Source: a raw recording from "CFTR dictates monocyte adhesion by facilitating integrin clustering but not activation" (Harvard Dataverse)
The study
The authors ask how CFTR, the protein mutated in cystic fibrosis, bears on monocyte adhesion. Flow-chamber recordings were made on three days, with or without the chemokine CCL2 and with 0, 10 or 50 µM CFTR inhibitor.

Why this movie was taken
It is one of many fields recorded to compare these conditions; nobody chose it for what it shows. Here CCL2 is present with 10 µM inhibitor (compound and timing not recorded); no addition during the movie is recorded. Monocyte source is not recorded for this assay (other folders use human blood monocytes). The paper describes a chamber coated with P-selectin and ICAM-1. 'Adherence' names the assay, not each cell's behaviour. Single greyscale transmitted-light view with DIC-like relief; no fluorescence, so integrins cannot be seen. Dark bands at top or bottom appear to be channel walls. Flow is right to left (inferred); shear stress and time since perfusion began are unknown. 512 x 512 px, about 0.97 µm per pixel (inferred). All 30 raw frames, 0.1 s apart (rate inferred), 0 to 2.9 s; fixed contrast, no registration or shading correction. Cell density differs between fields.

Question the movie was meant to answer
Under flow with CCL2 and 10 µM CFTR inhibitor, which monocytes stay in place, which move, and how fast, over about 3 s?

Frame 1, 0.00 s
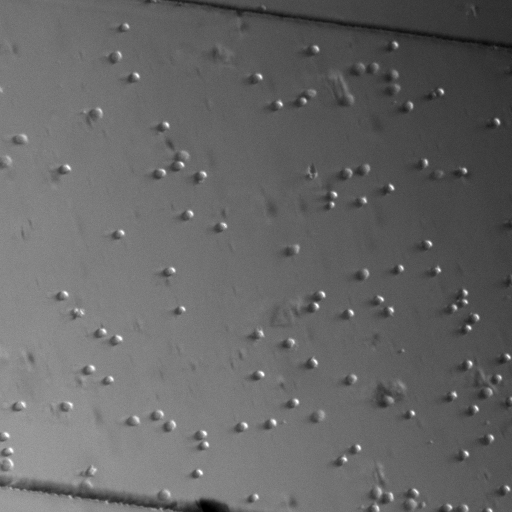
Monocytes, the white cells that leave blood at inflamed vessel walls, are being perfused through a chamber that stands in for that wall. According to the paper, its floor carries P-selectin and ICAM-1. In other work, P-selectin catches PSGL-1 on the monocyte through fast-breaking bonds, so the cell tethers and rolls against the drag. CCL2, acting through CCR2, then signals inside the cell so that β2 integrins bind ICAM-1 and bring it to a firm stop. CFTR, a chloride and bicarbonate channel, is reported to help integrins gather into clusters rather than to switch their affinity: CFTR-deficient monocytes activate integrins normally but cluster them poorly and adhere less (PMC13685610). Applying 10 µM inhibitor tests whether arrest suffers.

At this moment roughly a hundred cells lie between the channel walls, mostly singly, with some pairs and small clusters. Most are compact spheres about 10 µm across and similarly sharp, so they probably sit at or near the coated floor. Their roundness suggests that few have spread, the step that usually follows arrest by minutes. A minority are broader and paler, which could mean early flattening, another cell type or a different height, and a few have irregular outlines.

A single frame cannot separate arrested cells from rolling ones; displacement over the next 3 s will, though integrin state stays invisible.

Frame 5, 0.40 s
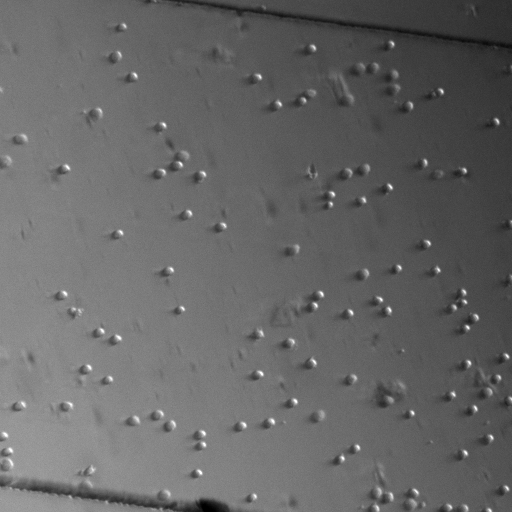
The population is already splitting into creeping and holding cells, which a single frame could not show. Most compact, round monocytes shift downstream by about 0.6-1.5 µm in 0.4 s, typically near 3 µm/s, and a few near the upper wall and elsewhere cover about 3 µm, reaching 8 µm/s. The broader, paler cells move about 0.1 µm or less, even beside moving neighbours, which favours early flattening and firm attachment over a different height.

The slow creep probably is rolling: P-selectin bonds break at the rear as new ones form at the front, with some β2 integrin bonds perhaps adding drag, since ICAM-1 binding slows selectin rolling in other leukocytes (PMC9692129). The stream itself is far faster. An unbound object, perhaps a cell, crosses the field as a faint streak in the first 0.2 s at 3 mm/s or more, about a thousand times the creep, so the creeping cells must be held back by the floor. Because close neighbours move at different speeds, differences in bonding explain the spread better than flow alone. Stationary cells may be integrin-arrested or only pausing; 0.4 s is too short to tell, and the inhibitor's effect cannot be read without the other conditions.

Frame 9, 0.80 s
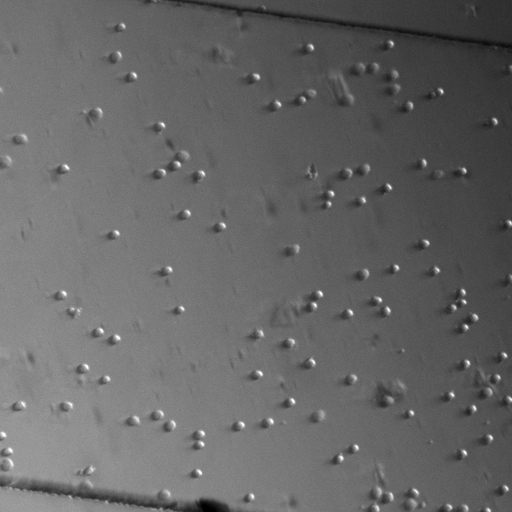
The monocytes keep sorting by adhesion strength, with no clear detachment or fresh capture. Most compact cells creep downstream another 0.6-1.3 µm, about 1.5-3 µm/s, and one isolated cell on the downstream side covers almost 4 µm, nearly 10 µm/s. Its speed rises and falls over several tenths of a second rather than in one jump, as expected when many short-lived bonds share the load; P-selectin rolling is the likely mechanism, though transient integrin bonds could slow it too.

Holding is not confined to broad, pale cells: several compact, round monocytes also stay in place, moving no more than about 0.2 µm. They may have arrested through integrins without spreading, or be pausing in a slow roll. In a touching pair near the lower wall, one cell advances about 1.8 µm while its partner covers about 1.1 µm, so it draws level and begins to pass, although both meet similar local flow. That again points to differences in each cell's bonds, perhaps in selectin ligand or in integrin activation or clustering, which this view cannot separate.

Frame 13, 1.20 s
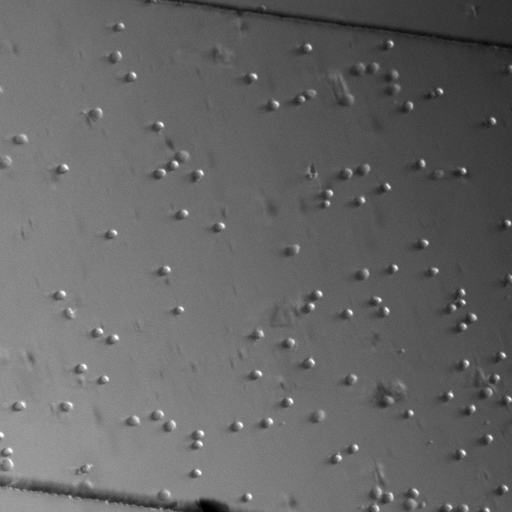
The compact monocytes continue to roll slowly, and two irregular cells now give a more direct sign that rolling involves turning. The lobed cell on the downstream side advances nearly 5 µm, 3 µm of it in the last 0.1 s, and the small projections trailing behind it fold into a more compact outline. A second, near the lower wall, shifts about 4 µm, partly across the stream, and also changes outline. Such quick changes during travel suggest that attached fragments or surface protrusions are being carried around as the cell rotates. Active blebbing or a loosely tethered clump flopping over remains possible.

The lobed cell's last step, near 30 µm/s, is a burst: some of its bonds probably let go together. Smooth cells usually creep 0.6-1.6 µm, with faster ones covering about 2.4 µm, or 6 µm/s. Several isolated round cells advance in small, fairly even increments, consistent with P-selectin bonds continually renewing. The broad, pale cells and some round ones still hold, now over 1.2 s for those followed, strengthening the case for arrest without proving integrin engagement. No clear detachment or new capture appears.

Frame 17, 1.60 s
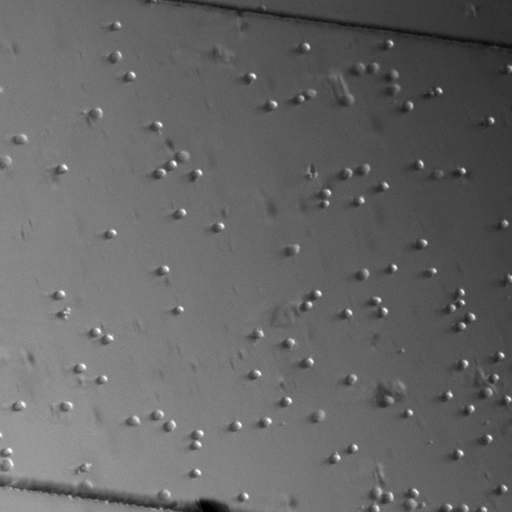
Rolling is plainly uneven: some monocytes move in a burst and then slow, as if bonds give way together and fresh ones catch the cell. On the downstream side, the upstream cell of a close pair advances about 5 µm, 3 µm of it within 0.1 s in the middle of the interval, while the cell ahead moves only about 2 µm, so the pair closes until the two nearly touch. In neutrophils rolling on P-selectin, the breaking of single load-bearing membrane tethers gives forward microjumps of this kind (PMC4928115). Variable bond or tether number probably explains the burst here, though no tether is resolved and the receptor stays unknown.

The nearby lobed cell also travels about 4 µm, mainly in the first 0.2 s, then slows while its small projections open out again on the upstream side. This fits turning, but a 10 µm cell rolling without slip would rotate only about an eighth of a turn over that distance. Different projections coming into view, or a loose clump flopping on its attachment, are therefore as plausible as one complete roll.

Most compact cells keep creeping 0.7-1.5 µm, while the broad, pale cells and several rounder ones still hold after 1.6 s.

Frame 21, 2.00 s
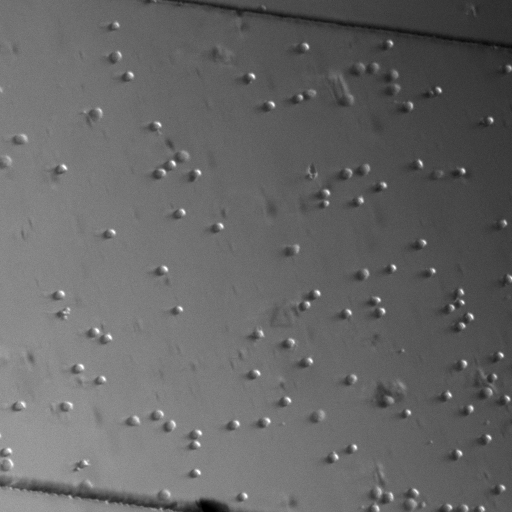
The lobed cell that led the field earlier has now nearly stopped: after travelling about 4 µm in the previous interval, it covers about half a micrometre in 0.4 s and keeps the same outline. The upstream cell of the neighbouring close pair also slows, from about 5 µm to 1 µm. Fresh bonds probably caught both cells after their bursts, giving stop-and-go rolling. The lobed cell still creeps at a little over 1 µm/s, whereas the holding cells move about 0.1 µm or less, so it looks like a slow roll rather than firm arrest.

Near the lower wall, the irregular cell changes outline again, its main body swinging across the stream while a small fragment stays attached. That favours tumbling or a clump pivoting about its attachment over active blebbing. Near the upper wall, a holding cell abruptly acquires a tiny attached body at 1.7 s, with a faint strand running to a fixed spot on the floor. It may have caught a passing fragment, or a membrane strand may have come into view; the cell itself does not move.

Most compact monocytes keep creeping 0.5-1.3 µm, the faster ones about 2.4 µm (6 µm/s). A group of three rounder cells near the lower wall holds while cells just upstream advance, as do the broad, pale cells. This persistence to 2.0 s supports stable adhesion in a subset, with CCL2 and the CFTR inhibitor present.

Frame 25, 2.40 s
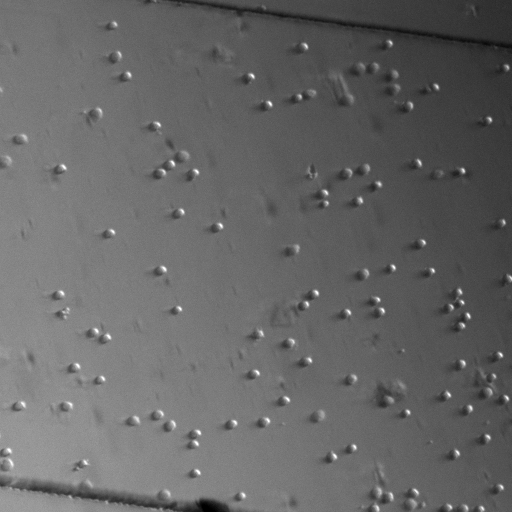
The monocytes keep rolling in stops and starts, and the larger steps are now taken by different cells, as expected if bonds are lost and renewed separately on each one. Among the mid-channel group, a compact cell advances about 5 µm, nearly 4 µm of it in the last 0.2 s, while the pale neighbours stay in place and a nearby round cell moves less than 1 µm. Near the upper wall, a doublet that had only crept shifts roughly 4 µm late in the interval, partly across the stream. Its two members move together, so they probably adhere to each other and swung or slipped when a shared attachment yielded.

The lobed cell has not stopped: it has crept about 1.2 µm over the last 0.8 s, near 1.5 µm/s. Slow rolling on renewed bonds therefore fits better than arrest. The irregular cell near the lower wall also pauses, moving about 0.4 µm.

Most other compact cells creep 0.6-1.4 µm, roughly 1.5-3.5 µm/s. The broad, pale cells and the rounder trio still hold at 2.4 s, with no clear detachment.

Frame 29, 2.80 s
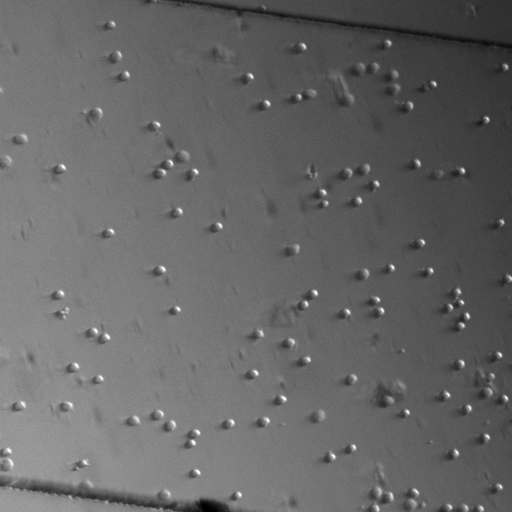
The monocytes still divide into rolling and holding cells, and rolling speeds differ even within a touching pair: in the lower half of the channel, one member advances about 2.5 µm while its partner moves about 1 µm. They remain close, so the faster one could be swinging around its neighbour as well as rolling on its own bonds. An isolated cell nearby and another by the lower wall cover 3-4 µm, roughly 8-9 µm/s, the latter with 2 µm in a single 0.1 s step, while most compact cells creep 0.6-1.5 µm.

The doublet near the upper wall shifts partly across the stream again, its brighter, upstream member moving about 4 µm and its partner about 3 µm, so the pair's axis turns a little. That supports pivoting about a remaining attachment over a simple slip.

The lobed cell creeps almost another micrometre, so it is still rolling slowly, while the broad, pale cells and rounder trio hold throughout. Stable adhesion therefore remains possible with 10 µM inhibitor, but whether CFTR inhibition makes arrest rarer requires the other conditions. No clear detachment appears.

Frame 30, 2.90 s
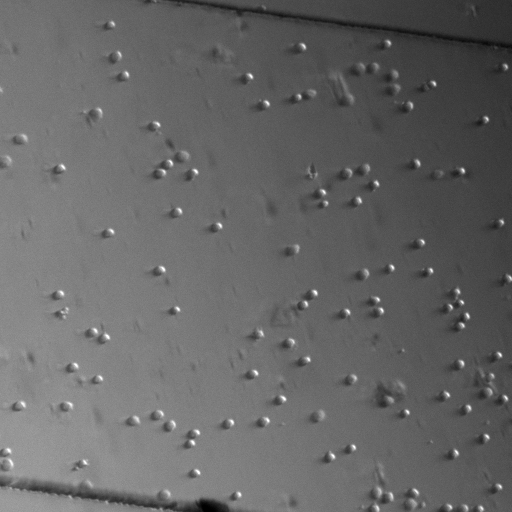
The monocytes end the recording in the same two states, with no new behaviour in this last 0.1 s. Rolling cells advance about 0.2 µm, the fastest about 0.6 µm. Such small steps are what a creep of 2-4 µm/s predicts, so apparently still cells cannot be called arrested from this step alone. The small, unequal advances still fit rolling on rapidly renewed bonds, probably P-selectin with PSGL-1.

The longer record is more telling: the broad, pale cells and rounder trio have held for essentially all 2.9 s, ending within about 0.1-0.2 µm of where they began, whereas the lobed cell has crept on after its burst and never arrested. The holding cells resist the same flow that carries their neighbours, probably through β2 integrins on ICAM-1, though long-lived selectin bonds are not excluded over 3 s. Both rolling and sustained holding therefore occur with CCL2 and 10 µM inhibitor; whether inhibition shifts the balance needs the matched conditions.

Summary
Perfused monocytes meet a floor reported to carry P-selectin and ICAM-1. In other work, short-lived selectin–PSGL-1 bonds support rolling, and CCL2 engages the β2 integrins that arrest cells; CFTR-deficient monocytes cluster these integrins poorly although they activate them (PMC13685610).

By 0.4 s the population had split, and it stayed split to 2.9 s. Of about 90 cells followed, some two thirds travelled 2-16 µm along the channel, averaging 1-6 µm/s (median 2.7), with brief 0.1 s bursts up to about 30 µm/s. The rest, including broad, pale cells and several round ones, almost all moved less than 0.3 µm, so the two groups do not overlap.

Unbound objects crossed as faint streaks at 2-3 mm/s, about a thousand times faster than the creep, so creeping cells were bound. Neighbours under similar flow behaved differently and their bursts were not synchronous, so bonding, not flow pulses, probably set each cell's speed. The lobed cell burst forward until about 1.4 s, then slowed to 1-2 µm/s without arresting. The irregular cell near the lower wall tumbled, then paused by 2.4 s. I saw no cell detach, and no cell captured from the stream within the field.

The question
Partly answered. Comparing 0.00 with 2.90 s separates the cells. The broad, pale monocytes, the rounder trio near the lower wall and some single round cells stayed in place. Most compact cells moved at 1-5 µm/s, consistent with rolling. The frames at 0.80, 1.60 and 2.40 s show that this travel was progressive but uneven.

The movie does not show whether stationary cells were held by integrins, or would hold longer than 3 s. Speeds also depend on the inferred scale and frame rate. Sustained holding occurs with CCL2 and 10 µM inhibitor, but this field cannot show an effect of CFTR inhibition. Two other fields of the same condition differ widely, with roughly one cell in ten stationary in one and nearly all in the other, so many matched fields, with known flow, are needed.

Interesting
1. Holding cells are often broader and paler than rolling ones; as a group they have clearly lower contrast and a slightly larger footprint. They may have arrested earlier and begun flattening, or be a different cell type or monocyte subset. The association is clear, its cause uncertain. Staining for CD14, CD16 and active β2 integrin, with recording from first contact, would separate these.

2. In a touching pair near the lower wall, the initially upstream cell draws level by about 0.8 s and leads by nearly 4 µm at 2.90 s. It may simply roll faster, or pivot on a cell–cell bond, perhaps leukocyte L-selectin binding PSGL-1. The overtaking is clear; the bond is a guess. Blocking L-selectin and tracking many pairs would test it.

3. The doublet near the upper wall creeps until about 2.2 s, then moves obliquely, while most rollers follow the channel. It may pivot around an off-centre attachment or tether. In neutrophils on P-selectin, a tether break makes the cell jump forward (PMC4928115). I am moderately confident of pivoting, not of a tether. Faster, higher-magnification imaging with a membrane dye could reveal one.

